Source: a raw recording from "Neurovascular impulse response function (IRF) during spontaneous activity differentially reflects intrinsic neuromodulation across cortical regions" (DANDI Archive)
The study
The authors use widefield imaging of dorsal cortex in awake, head-fixed mice to ask whether the coupling between spontaneous neuronal activity and blood changes depends on neuromodulators such as norepinephrine.

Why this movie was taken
It is one of many recordings, from a series made before and after noradrenergic receptor blockers; this run is 80 to 90 min after injection. The mouse is a female Thy1-jRGECO1a (Thy1_301; genotype field GRAB_NE) with a cannula and a window over one hemisphere. No stimulus is given. Left: population calcium (jRGECO1a; single cells not resolved), -7.1 to +17.5% dF/F. Right: total haemoglobin from reflectance (blood volume; dilating vessels brighten), -3.1 to +4.2 uM. Both show the same field, nominally anterior up but possibly rotated or mirrored, as change from each pixel's clip median, so no change is grey, not black. The excerpt is 54 s of a 10 min run, one frame per 0.3 s; every second haemoglobin frame is interpolated. Images are smoothed and haemoglobin-corrected; vessel artefacts can remain and motion was not corrected by the movie's makers. Whisking and body movement rise above their usual level at 0-4 s and 34-36 s; pupil is 20-23% of eye diameter (recording median 18). Scale not recorded.

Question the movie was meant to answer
How do spontaneous calcium and blood volume vary across the cortex, and how are they related, under noradrenergic blockade?

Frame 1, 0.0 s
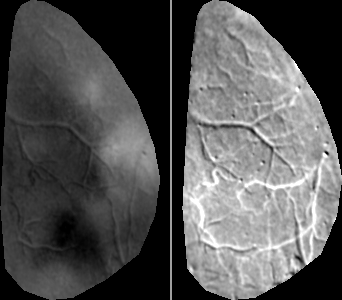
Layered cortical circuits lie beneath a pial network of arteries and draining veins. Thy1-driven jRGECO1a reports pooled calcium, mostly from excitatory neurons and their processes, while total haemoglobin reports local blood volume. In other work, active neurons, interneurons and astrocytes relax arteriolar smooth muscle, and blood volume typically rises about a second or more after activity. Locus coeruleus neurons release norepinephrine with arousal and movement; it alters neuronal excitability and can constrict arterioles. With its receptors blocked, this run asks how spontaneous activity and blood volume still relate.

The cortex is already unevenly active while the mouse moves: calcium is above its clip median in a nominally lateral patch, perhaps somatosensory, but well below it in a posterior patch, with much of the rest near median. Blood volume follows a different map. It is modestly raised across most of the tissue and strongly along tortuous, interconnected posterior and lateral vessels, probably dilated pial arteries. These run beside the low-calcium patch too, so the dilation probably reflects earlier activity, upstream-conducted relaxation or a systemic influence; one frame cannot separate these. The large branching vessel, perhaps a vein, has paired bright and dark edges that suggest slight brain displacement rather than dilation.

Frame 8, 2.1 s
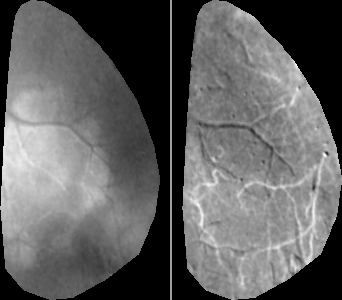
Cortical activity passes between areas within about two seconds and ends in a broad medial activation. Calcium first rises in anterolateral cortex beside the earlier lateral patch, while medial tissue and a small compact region next to it fall well below their medians. By 1.2 s that compact region has reversed to become one of the most active, and by 2.1 s calcium is high across the medial and central cortex, with a fairly sharp lateral border and quieter lateral and posterior cortex. This border suggests that areas are recruited together through shared thalamic or cortical input, rather than by one wave spreading evenly. The mouse is moving, so sensory feedback or arousal may contribute, but receptor blockade need not abolish either.

Blood volume goes the other way, and not only in the posterior and lateral arteries: the whole field, medial tissue included, loses about 0.6 uM in essentially one step near 1.5 s. Arteries regaining tone locally would hardly change every tissue together so fast, so a systemic or optical influence such as blood pressure, breathing or pulse probably contributes. No matching medial rise is visible yet, as expected if the vascular response lags; later frames must test whether it follows.

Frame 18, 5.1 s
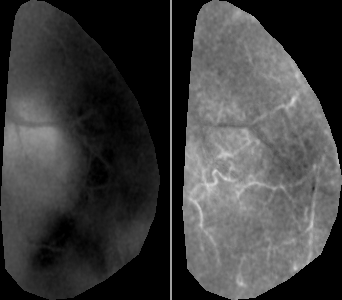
The medial cortex reaches the peak of its burst and its blood supply then follows. Calcium climbs to the top of the range at 2.7-3.3 s, then falls to a modest elevation by 5.1 s, as firing subsides and neurons clear calcium. Lateral cortex drops well below its median, perhaps through reduced shared input or local inhibition. Small posterior and lateral patches activate briefly (about 3.6-4.5 s and 4.2-4.5 s) and are gone by 5.1 s, so areas still switch separately.

The medial blood-volume rise awaited earlier starts by 3.6 s, about 1 s after calcium nears its peak, and fine arterial branches are newly prominent by 4.2 s. A second step down across the whole field near 4.5 s then lowers absolute values everywhere, but medial tissue stands further above the rest by 5.1 s. Lateral tissue ends below its median mostly through that shared step, so its loss says little about its own quiet neurons. The medial pattern favours local neurovascular coupling surviving the blockade, although one event cannot prove it. The paired vessel edges swap sides between 2.4 and 3.6 s, as a brain shifting to and fro would make them, rather than vessels changing calibre.

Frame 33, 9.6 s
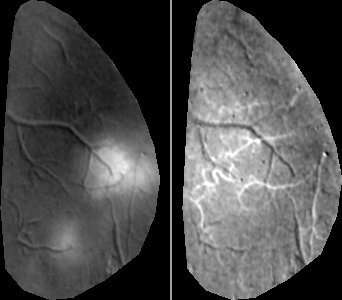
Lateral and posterior cortex now switch rapidly between quiet and active states while the medial arteries stay dilated. The lateral patch, deeply quiet at 6.0 s, is active at 6.6-7.2 s, quiet at 8.1 s, recruited at 8.4-9.0 s, briefly silent at 9.3 s and strongly active at 9.6 s. A posterior patch is low at 6.6-7.2 s, active at 7.8-8.4 s, low at 8.7-9.0 s and active at 9.6 s. Such reversals probably reflect slow, locally synchronised up and down states, as in quiet wakefulness, drowsiness or non-REM sleep. Medial calcium no longer stays raised: it dips below its median at 6.3 and 7.5 s, with only modest recoveries between.

Blood volume cannot follow each reversal. The medial arteries and tortuous loop strengthen through 9.6 s apart from a dip near 8.4 s, probably integrating the first burst and the activity after it, so the response peaks well after the 1-2 s at which it starts. Lateral blood volume is lowest near 8.4 s, then climbs to about its median by 9.6 s, probably a delayed answer to the bursts since 6.6 s.

The dip near 8.4 s is the third step down shared by the whole field, roughly 3 s apart, and paired vessel edges swap sides again between 7.8 and 9.0 s without reported movement. Both suggest a bodily rhythm such as breathing or pulse, perhaps sampled too slowly, rather than local changes of arterial tone.

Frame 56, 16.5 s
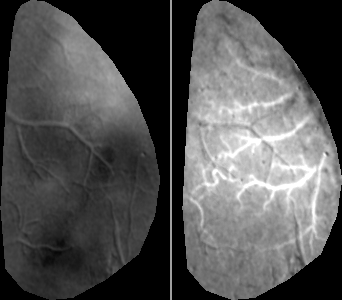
Repeated lateral bursts, some recruiting much of the hemisphere, widen the arterial dilation. Lateral cortex is near its median at 10.8 s, fires together with central and anterior cortex at 11.1-11.4 s, passes the top of the range near its margin at 12.3 s, lapses at 12.9 s and fires again at 13.2 s while calcium rises across much of the hemisphere. By 14.1 s central cortex and part of that lateral patch are well below their medians, probably a synchronised down state. After one more lateral burst at 14.4 s, activity moves on, briefly to a posterior strip (15.3 s) and to anterolateral cortex (16.2-16.5 s).

Lateral arterial branches are already brighter at 12.6-13.2 s, probably answering the earlier bursts. Central and lateral arteries reach a first maximum at 14.4 s, lose volume with the whole field near 14.7 s, and the lateral ones are as wide again by 16.5 s over now-quiet tissue. Their trunks dilate toward the lateral margin, and anterior branches join, consistent with relaxation conducted upstream through probable middle cerebral artery branches, as after sensory stimulation in awake mice (PMC7481125), though widespread activity or a systemic influence could contribute. Blood volume thus sums bursts over seconds. The large branching vessel does not brighten with them, supporting its identity as a vein.

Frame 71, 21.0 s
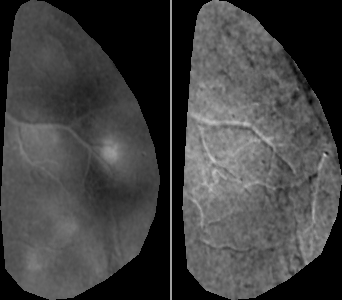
The arteries are constricting back toward resting tone, while cortical activity keeps moving between areas. Calcium activity shifts from anterolateral cortex posteriorly along the lateral margin (16.5-18.0 s), then most of the hemisphere falls silent at 18.6 s, deepest in central and lateral tissue, probably another synchronised down state. A small posteromedial patch stays active, so the silence is not global. Activity then returns area by area: the lateral margin and an anterior patch at 19.2-19.5 s, lateral cortex strongly with central cortex at 20.1 s, and by 21.0 s a compact lateral focus in tissue silent 2.4 s earlier.

Blood volume falls unevenly. The lateral arteries drop from about 4 uM to their median by 21.0 s despite the lateral activity at 18.0, 19.5 and 20.1 s, and anterior branches drop with them, while central-medial tissue keeps about 1 uM. Two parts of the fall, near 17.1 and 20.7 s, are steps shared by the whole field; the extra lateral and anterior loss is probably smooth muscle regaining tone as dilator signals from earlier bursts wane. With the receptors blocked, noradrenergic constriction is a less likely cause. Any response to the newer activity may still be pending. The presumed vein looks bright but has a dark edge and no excess volume across its full width, so displacement rather than delayed drainage probably explains it.

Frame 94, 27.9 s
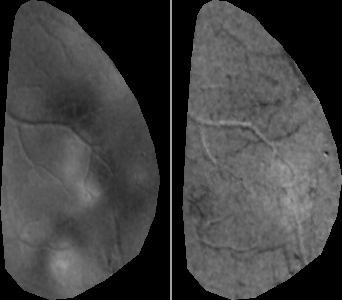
Cortical neurons fire in a series of strong bursts whose blood supply answers only seconds later, and unevenly. From the compact lateral focus, activity at 22.2 s involves a band from anterior-central to lateral cortex; by 23.4 s its strongest part lies farther posterior, and lateral cortex fires once more at 24.0 s. Much of the band is deeply silent at 24.6 s, probably a down state, yet a focus at the lateral margin bursts strongly at 24.9-25.2 s. Anterolateral cortex reactivates at 25.5 s, then falls silent as a lateral-to-posterior arc fires at 26.4-26.7 s; by 27.9 s only its posterior patch still leads.

Lateral blood volume is low while that tissue fires at 22.2-24.0 s, probably an after-effect of the earlier constriction and silence. It returns toward median, then rises diffusely by 27.9 s where these bursts overlapped, consistent with summed, lagged local coupling, perhaps through small arterioles and capillaries. Central-medial tissue stays raised until about 23.4 s, so the earlier dilation ends later there. Anterior tissue shows only recovery, and posterior medial arteries are below median.

The vein signal vanishes by 22.2 s and edges return on many vessels by 25.8 s, again as displacement would.

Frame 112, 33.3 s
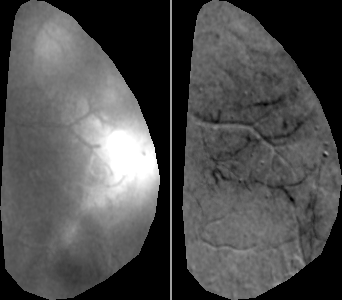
The lateral cortex, perhaps somatosensory, fires its strongest burst so far while its arteries are constricted. Activity first keeps switching: a lateral focus with posterior and anterior patches at 28.8-29.4 s, central cortex below median at 29.7-30.3 s while the lateral margin fires, an anterior-central band at 31.5 s, then an anterolateral patch at 32.4 s. At 32.7 s nearly the whole hemisphere falls silent, probably a down state, and 0.3 s later lateral neurons fire out of it: their calcium goes from well below median at 32.7 s past the top of the range by 33.3 s. Reported movement begins at about 34 s, so the burst may belong to a movement or arousal transition, but recovery from a down state needs no movement.

The diffuse lateral blood-volume rise peaks at 28.8 s, about 2-5 s after the bursts that probably drove it, has more than halved by 30.0 s and is gone by 32.4 s. Meanwhile anterior, central and then lateral arteries drop progressively below median, despite scattered activity. Smooth muscle is probably regaining tone after the silences, or responding to a non-noradrenergic or systemic constrictor; incomplete blockade is also possible. The last loss, near 32.1 s, is again a step shared by the whole field. Any dilation from this burst should still be pending.

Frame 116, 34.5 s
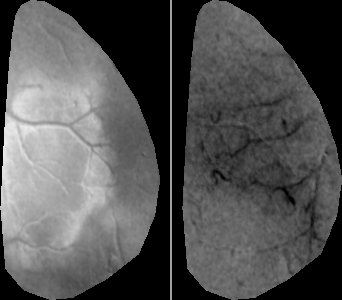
The cortex switches within 1.2 s from a lateral burst to broad medial activation as movement begins. Lateral calcium has about halved at 33.6 s, as activity spreads to anterolateral cortex, and lies near or slightly below its median at 33.9-34.2 s, so the burst was brief and no deep silence follows it. Anterolateral and posterior patches stay active separately meanwhile. By 34.5 s medial and central neurons are recruited almost together, along with the compact lateral area, stopping sharply at the quieter lateral margin; a posteromedial oval, perhaps a visual area, is recruited less.

This layout resembles the 2.1 s activation, also near movement, so a shared arousal or motor-related input probably recruits these areas even under blockade. It fits movement better than the preceding lateral burst, which was already over at movement onset.

Arteries remain constricted: the tortuous posterior and lateral branches are uniformly below median as paired edges fade, so displacement alone cannot explain them. The lateral burst has evoked no visible dilation yet, still within the expected lag.

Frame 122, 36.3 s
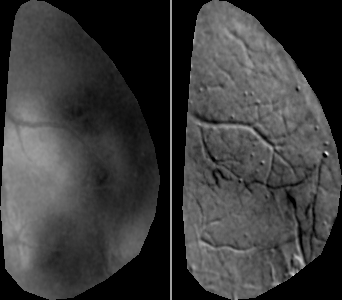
The medial cortex fires its second strong burst while the mouse moves, then recruitment shrinks toward the midline as movement ends. Calcium reaches the top of the range across medial and central cortex at 34.8-35.1 s, most intensely medially, then recedes from the lateral border inward, leaving a modest medial elevation by 36.3 s. Anterolateral and lateral cortex fall to about 4% below their medians and posterior tissue slightly less, probably as shared excitatory drive wanes and local networks enter down states; the posteromedial oval only returns to its median. The speed of the decline also includes calcium clearance and indicator decay. A posterolateral patch fires separately until about 36.0 s.

Central blood volume is below median during the burst, after another step down shared by the whole field near 34.5 s. It then turns: central tissue climbs from about -1.9 to -0.5 uM and the medial arteries begin to widen by 36.0-36.3 s, a little over 1 s after the calcium peak, as expected of a local response starting from a constricted state. Anterior tissue regains its median over the same time and lateral arteries regain some volume, so a broader recovery of tone contributes. The posterior tortuous arteries stay low. Returning paired edges blur the pial arteries.

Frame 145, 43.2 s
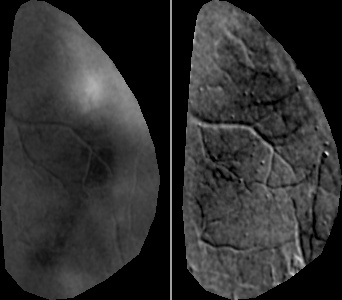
Medial blood volume climbs after the movement-related burst by about as much as after the first one, but only back to its median because it started low, while lateral tissue loses volume after its neurons fall quiet. Medial arteries gain about 2 uM between 34.8 and 39.6 s, interrupted by another whole-field step near 37.5 s, and medial tissue ends above the rest of the field. The branches do not stand out as at 4.2-5.1 s because they only return to their reference. Lateral and anterolateral neurons stay quiet from 36.6 s and are deepest near 38.7-39.0 s. Lateral-margin blood volume falls below the rest of the field from 37.8 s and the loss spreads anterolaterally by 40.8 s. Both this diffuse loss and the fade of the paired edges at 38.7 and 40.8 s argue against displacement. Probably dilator signals wane with firing, so coupling also works downward, though a broader constrictor influence could contribute.

Cortical activity returns as a strong central and compact lateral burst at 39.3-39.6 s, then as lateral-to-posterior arcs at 40.5 s and 41.7-42.0 s; the arc is silent by 43.2 s, when an anterolateral patch leads. Central blood volume is low at 43.2 s despite the 39.6 s burst, partly through one more whole-field step, so coupling is not uniform; any response to the arcs may still be pending.

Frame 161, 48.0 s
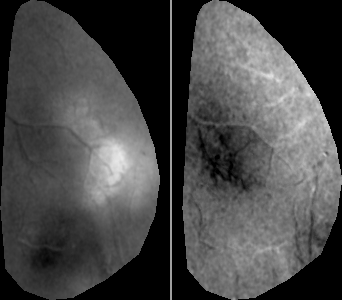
Two vascular territories diverge: anterior and lateral tissue gains blood volume while a central-medial territory loses it. Alternating activity accompanies this. Anterolateral and posterior patches fire at 44.1 s over a deeply silent lateral cortex, which bursts within 0.6 s, falls quiet as those patches return at 45.3-45.6 s, then fires strongly at 46.2-46.5 s. Much of the hemisphere is silent at 47.7 s and lateral cortex bursts again at 48.0 s, when posterior tissue is silent. Such alternation probably reflects local up and down states, perhaps with competition between areas.

Anterior and lateral tissue gains volume from about 43.8 s and, after a brief whole-field step near 45.9 s, its arterial branches are clearly raised by 48.0 s, as expected from summed, lagged responses to repeated firing. The rise extends into less active anterior tissue, so conducted dilation may contribute. Central-medial volume is already low at 43.2 s, falls further to a minimum near 46.2 s, and recovers only slightly by 48.0 s, despite modest calcium at 44.7 s. This may be an undershoot after the 39.6 s burst or local constriction; the opposite changes argue against a purely systemic cause.

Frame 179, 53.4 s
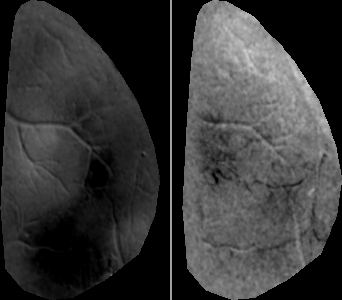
Lateral cortex repeats its cycle of silence and burst, and its strongest firing again rises out of silence. The burst that began at 48.0 s peaks at 48.3 s and is over by 48.9 s. A patch nearer the lateral margin fires weakly at 49.8 s, then anterior and posterior patches at 50.7 s while a compact lateral area is silent; the margin is active once more at 51.0-51.3 s. Lateral neurons are below median at 51.9 s, fire from 52.2 s and pass the top of the calcium range at 52.5 s, with broad anterior recruitment; by 53.4 s lateral and posterior cortex are deeply silent, probably a down state, while medial cortex stays near its median. No movement is reported here, which further weakens any link between the similar 33.3 s burst and movement.

The anterior and lateral arteries stay dilated to about 51.0 s, apart from a whole-field dip near 48.6 s, consistent with summed earlier bursts. They then lose about 1 uM, largely in a step shared by the whole field near 51.3 s, and change little during the burst itself. Central-medial volume partly recovers before that step, favouring a transient undershoot or local constriction. At 53.4 s a lateral arterial branch and nearby tissue are slightly below median, perhaps returning tone, while anterior tissue stays raised. Any dilation from the last burst is still pending.

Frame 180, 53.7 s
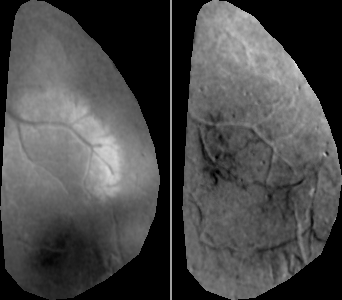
Neurons across central and lateral cortex leave their silence together, firing within a single 0.3 s step. Calcium rises well above median along an arc from central to lateral cortex, strongest in the compact lateral area that was deepest in silence, and goes from below to above median in anterior tissue. A posterior patch stays silent, so the switch is widespread but not global. This abrupt reversal supports the down-state reading and probably marks a synchronised up state, driven by recurrent excitation with shared thalamic or cortical input; at this frame rate its origin and direction are unresolved. No movement is reported, so rapid, broad recruitment does not require it.

Blood volume keeps its previous map: central-medial tissue and posterior arteries remain low, anterior tissue slightly raised. The sharper vessel contrast may reflect displacement or interpolation rather than new arterial tone. Dilation from this burst, and from that of 52.5 s, would fall largely beyond the excerpt, so their coupling remains untested here.

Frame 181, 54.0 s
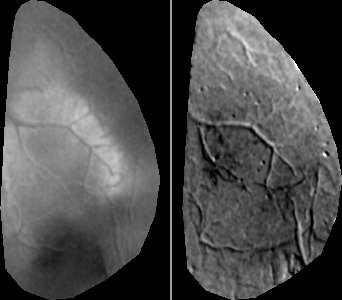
The up state spreads toward the midline as its lateral part begins to wane. Calcium stays high along the central-to-lateral arc but has eased at its lateral end and most clearly in the lateral tissue outside it, while medial neurons and a strip along the midline, reaching posteromedially, become more active. The silent posterior patch shrinks at its medial and anterior edges, though its core stays below median. This sequence suggests excitation recruiting neighbouring areas through cortical or thalamic connections, after the near-simultaneous start. The layout partly resembles the medial activations at 2.1 and 34.5 s, but no movement is reported, so that pattern is probably not exclusive to movement.

Blood volume falls by about 0.4 uM across the field from its level at 53.4 s, arteries somewhat more, while its map is kept: anterior tissue slightly raised, central-medial tissue low. A change shared by all tissue within 0.6 s fits the whole-field steps seen roughly every 3 s better than an answer to this burst. Paired edges sharpen on many vessels and small spots, favouring displacement over new arterial tone. The excerpt ends before this burst's vascular response, and alone it cannot show what blockade changed.

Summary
Cortical networks alternate between synchronised firing and silence, and arterial smooth muscle responds more slowly, apparently summing bursts over seconds. Pooled jRGECO1a calcium reports mainly excitatory neurons; total haemoglobin reports blood volume.

During early movement, activity passed from lateral to medial cortex, peaking at 2.7-3.3 s; medial blood volume rose from 3.6 s and strengthened to 9.6 s and beyond. Repeated lateral bursts (11.1-14.4 s) were accompanied and followed by broad arterial dilation, at its height from 14.4 to 16.8 s, which relaxed laterally by 21.0 s. Lateral bursts between 22.2 and 26.7 s preceded a diffuse local rise that peaked at 28.8 s. Arteries then constricted, and an intense lateral burst at 33.0-33.3 s, following near-global silence at 32.7 s, occurred against low volume. Movement accompanied a second medial burst (34.5-35.4 s), after which medial volume climbed back to about its median by 39.6 s. From 43.8 s anterior and lateral tissue gained volume while central-medial tissue lost it until 46.2 s. Lateral cortex burst at 52.5 s, fell silent at 53.4 s and fired again with central cortex at 53.7 s, beyond which vascular responses are unseen.

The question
This movie answers the question partly. Calcium varies as local patches and broad states that reverse within about a second; blood volume varies over several seconds along arterial territories. They are related by lag and summation, not frame by frame: with field-wide changes removed, local blood volume follows local calcium best after about 3-4 s, though only modestly (mean correlation about 0.3). In a baseline excerpt from the same mouse the best lag was about 1.2 s, close to published values for awake rest (PMC7758068), and in an earlier blockade excerpt about 3 s. Slower coupling under blockade is therefore possible, but these are single short excerpts and the baseline mouse was more active with a wider pupil, so arousal could explain it. Coupling is uneven: central volume was low at 43.2 s after the 39.6 s burst. About every 3 s blood volume also drops by roughly 0.6 uM everywhere at once, probably a bodily rhythm such as breathing or pulse sampled too slowly, and displacement blurs some vessels; neither should be read as local tone.

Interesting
1. Two medial bursts gave similar gains in blood volume, about 1.5 uM in the arteries from 3.0 to 7.2 s and about 2 uM from 34.8 to 39.6 s, although the second began below median and so looked weak. The size of a response may depend little on starting tone. Low to moderate confidence, from two events, with whole-field drops near both. Test by sorting many bursts by prior blood volume, or by delivering identical optogenetic bursts while measuring arteriole diameter.

2. Central-medial tissue lost volume while anterior and lateral tissue gained it (43.8-46.2 s). This could be post-burst undershoot, local vasoconstrictor interneuron activity or redistribution of flow. The divergence is fairly certain; its cause is not. Test with laser speckle flow imaging, two-photon arteriole diameters and interneuron silencing.

3. Lateral cortex repeatedly jumped from deep silence to intense firing within 0.3-0.6 s (32.7-33.3, 51.9-52.5 and 53.4-53.7 s), each time without reported movement at that moment. It may be a sensory area with strong recurrent or thalamic drive to up states. Reversals are clear; identity and mechanism are guesses. Test by mapping it with whisker or limb stimuli, then recording local field potentials and silencing thalamic input.

